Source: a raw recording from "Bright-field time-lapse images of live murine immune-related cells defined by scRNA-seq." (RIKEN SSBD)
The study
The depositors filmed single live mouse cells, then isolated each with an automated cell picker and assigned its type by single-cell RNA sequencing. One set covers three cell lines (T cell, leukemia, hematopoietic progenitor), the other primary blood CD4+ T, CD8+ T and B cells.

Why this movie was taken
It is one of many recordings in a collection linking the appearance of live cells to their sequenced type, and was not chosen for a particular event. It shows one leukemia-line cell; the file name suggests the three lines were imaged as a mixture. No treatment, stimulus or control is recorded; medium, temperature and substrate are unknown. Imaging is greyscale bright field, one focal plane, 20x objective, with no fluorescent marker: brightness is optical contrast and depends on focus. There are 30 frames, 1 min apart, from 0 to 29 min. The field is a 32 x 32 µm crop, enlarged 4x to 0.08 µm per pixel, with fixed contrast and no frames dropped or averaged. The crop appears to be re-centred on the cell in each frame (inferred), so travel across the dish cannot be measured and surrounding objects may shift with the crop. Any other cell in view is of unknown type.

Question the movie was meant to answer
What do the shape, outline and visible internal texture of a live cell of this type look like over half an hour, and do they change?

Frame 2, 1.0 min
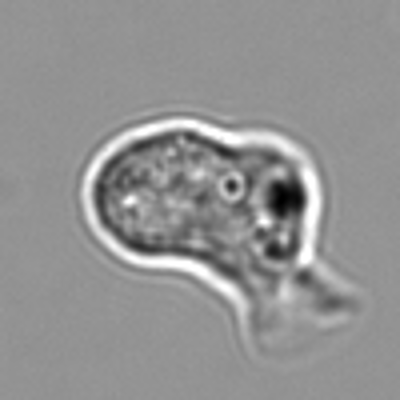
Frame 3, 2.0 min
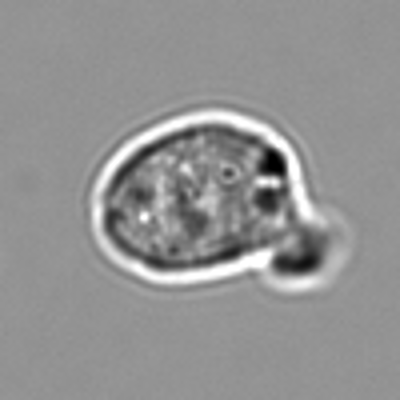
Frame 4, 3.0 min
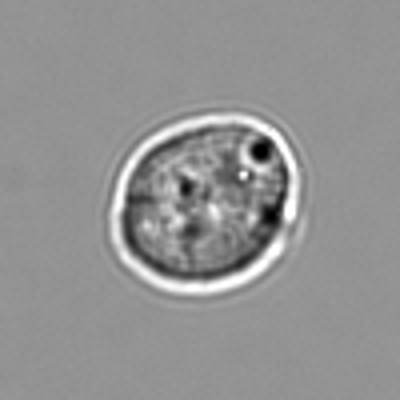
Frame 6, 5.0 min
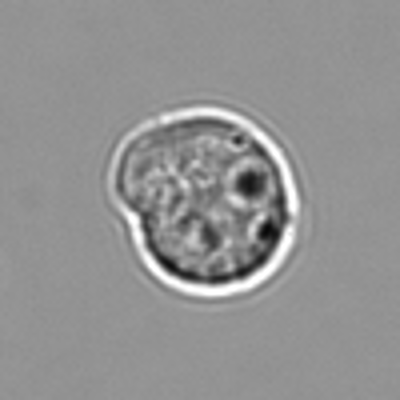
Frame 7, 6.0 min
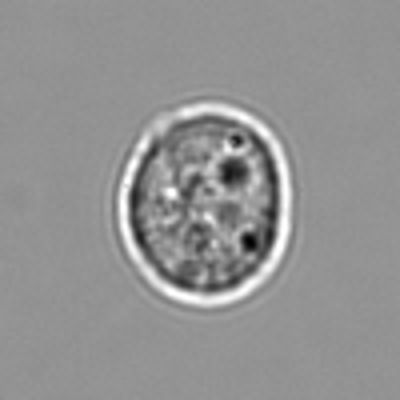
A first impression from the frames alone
A small ringed body keeps its place in the cell for almost the whole film while the large inclusions travel. Seen: in nearly every frame from 1 to 29 min (not clear at 8 and 9 min) a ringed, dark or bright dot lies a few micrometres from the cell centre on the same side, scattering by roughly 2 µm apart from brief jumps when the cell elongates. Over the same period the large inclusion crosses to the opposite half and back. The notes repeatedly offered rolling to explain inclusion movement, but substantial in-plane rotation should carry the ringed body along too. Inference: if it is one object, the cell barely rotates in plane, and the body is tethered, perhaps to the nucleus, the centrosomal region or a cortical patch, while other cargo moves freely. Its identity is unknown and it may be more than one body.

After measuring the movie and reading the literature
A slow granule that needs no tether
In one of one mouse leukemia cell tracked, a small ringed granule stayed in the same part of the cell for about 25 minutes while larger inclusions wandered, but a freely drifting granule with equally small steps would stay as close to home about one time in four, so no anchor is shown.

The test that the tether needs came out against requiring one, and the test that rotation needs failed. What remains is a real but ordinary difference in mobility between granules in one cell.

The cell is rounded and blebs intermittently, elongating at both ends of the film. It holds two large dark inclusions and a small body with a dark core and bright ring. In 23 of the 24 frames from 4 to 27 I could place the small body. It sits about 4 um up and right of the cell's centre with 1.21 um rms scatter, while the large inclusion scatters 2.97 um. Swapping the two inclusions cannot remove this contrast: the most favourable choice found leaves 2.92 um. The body is not a fixed pixel, and its contrast reverses as expected for a refractile sphere moving through focus.

Identity is less secure. A similar dot is on the other side in frame 1, frames 10 and 30 are not usable, and a blind detector ranks the body first in only 13 of 30 frames. That detector's picks cluster less here than in a movie where the body plainly wanders, so it gives residence no independent support. The body lies opposite the protrusion in 6 of 9 measurable frames.

A simulated untethered walker with the same one-minute MSD stays as close in 23% of runs. Keeping the measured step lengths and randomising their directions gives 24% for frames 11-27, 9% for the tightest stretch and 41% when elongation is included, with no clear anti-persistence between steps. The displacement curve does flatten, so weak confinement is possible. Varying distance from the edge argues against a fixed cortical patch; nuclear and centrosomal anchors are untestable without labels.

If one body is followed, the cell made no sustained in-plane turn shared by all its contents. Texture registration could not confirm this, and tilt about an axis near the body remains open.

Five other movies were opened and one comparison body was tracked, in a T-line cell; it wandered to every side (rms 3.26 um). The residence was repeated in 0 of 1, and the other leukemia-line cells were not tracked.

The record has no granule analysis and I found no paper. The nearest opened paper reports droplets in fed cells confined to under 1 um2 for 300 s. What is added is one unlabelled example over a longer time. A slow lipid-droplet-like granule is the best account; nuclear, centrosomal and lipid labels in 3D at shorter intervals would decide whether it is held.

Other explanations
1) Real tether (nucleus, centrosomal region, cortex), about 0.15. For: MSD plateau; body lies beside the rounded cell body near the neck in frames 2 and 28-29. Against: free-walk nulls not rejected; edge distance 1.6-4.9 um argues against a fixed cortical patch; no nuclear or centrosomal label, so the named anchors cannot be tested. 2) Several bodies in turn, about 0.18. For: frame 1 on the other side, gap at frame 10 and faint frames 8-9, 8 frames missed by the blind detector. Against: similar ring profiles in frames 11-19 and 27-29; steps <=1.77 um in frames 2-29. 3) Fixed optical or processing artefact, <0.02. 4) Rolling carrying everything: sustained in-plane rotation is excluded only if the body is one object. The independent test failed: texture correlation was weak, with averaged peaks near 0 deg at lags 1-2 only, 22 and 40 deg at lags 5 and 8, although a synthetic control was recovered. Tilt about an axis near the body remains possible.

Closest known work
Nearest: PMC10582609 (opened by passages): lipid droplets in well-fed cells stay within <1.0 um2 over 300 s; starved ones alternate confined and directed states. Same: a droplet-like body that stays local. Differs: fluorescent label, shorter times, other cells. Left as new: only one unlabelled example over about 25 min in a leukemia-line cell. PMC6922317 (opened): label-free nucleus and lipid-droplet rotation at 0.2-13 deg/min in mouse embryonic stem cells; same use of droplets as rotation landmarks, opposite outcome. PMC4895713 (opened by passages): most fungal peroxisomes and lipid droplets move diffusively; organism and labels differ. PMC4802043 (opened by passages): centrosome tethered to nucleus in resting B lymphocytes; a possible anchor, but not a bright-field granule. PMC3608657 (not opened; search result): leukocyte lipid bodies by electron tomography.

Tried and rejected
Blind template detection as a tracker: 13 of 30 first-rank hits, and a higher pooled resultant in the wandering control than here. Polar texture correlation for whole-cell rotation: pairwise angles scattered widely at r 0.14-0.52 and averaged curves weak. Background-speck registration: r 0.30-0.79, not relied on. Automatic protrusion mask: misses blebs visible in frames 6, 10, 11 and 23. Tethering as a necessary explanation: random-walk nulls not rejected.

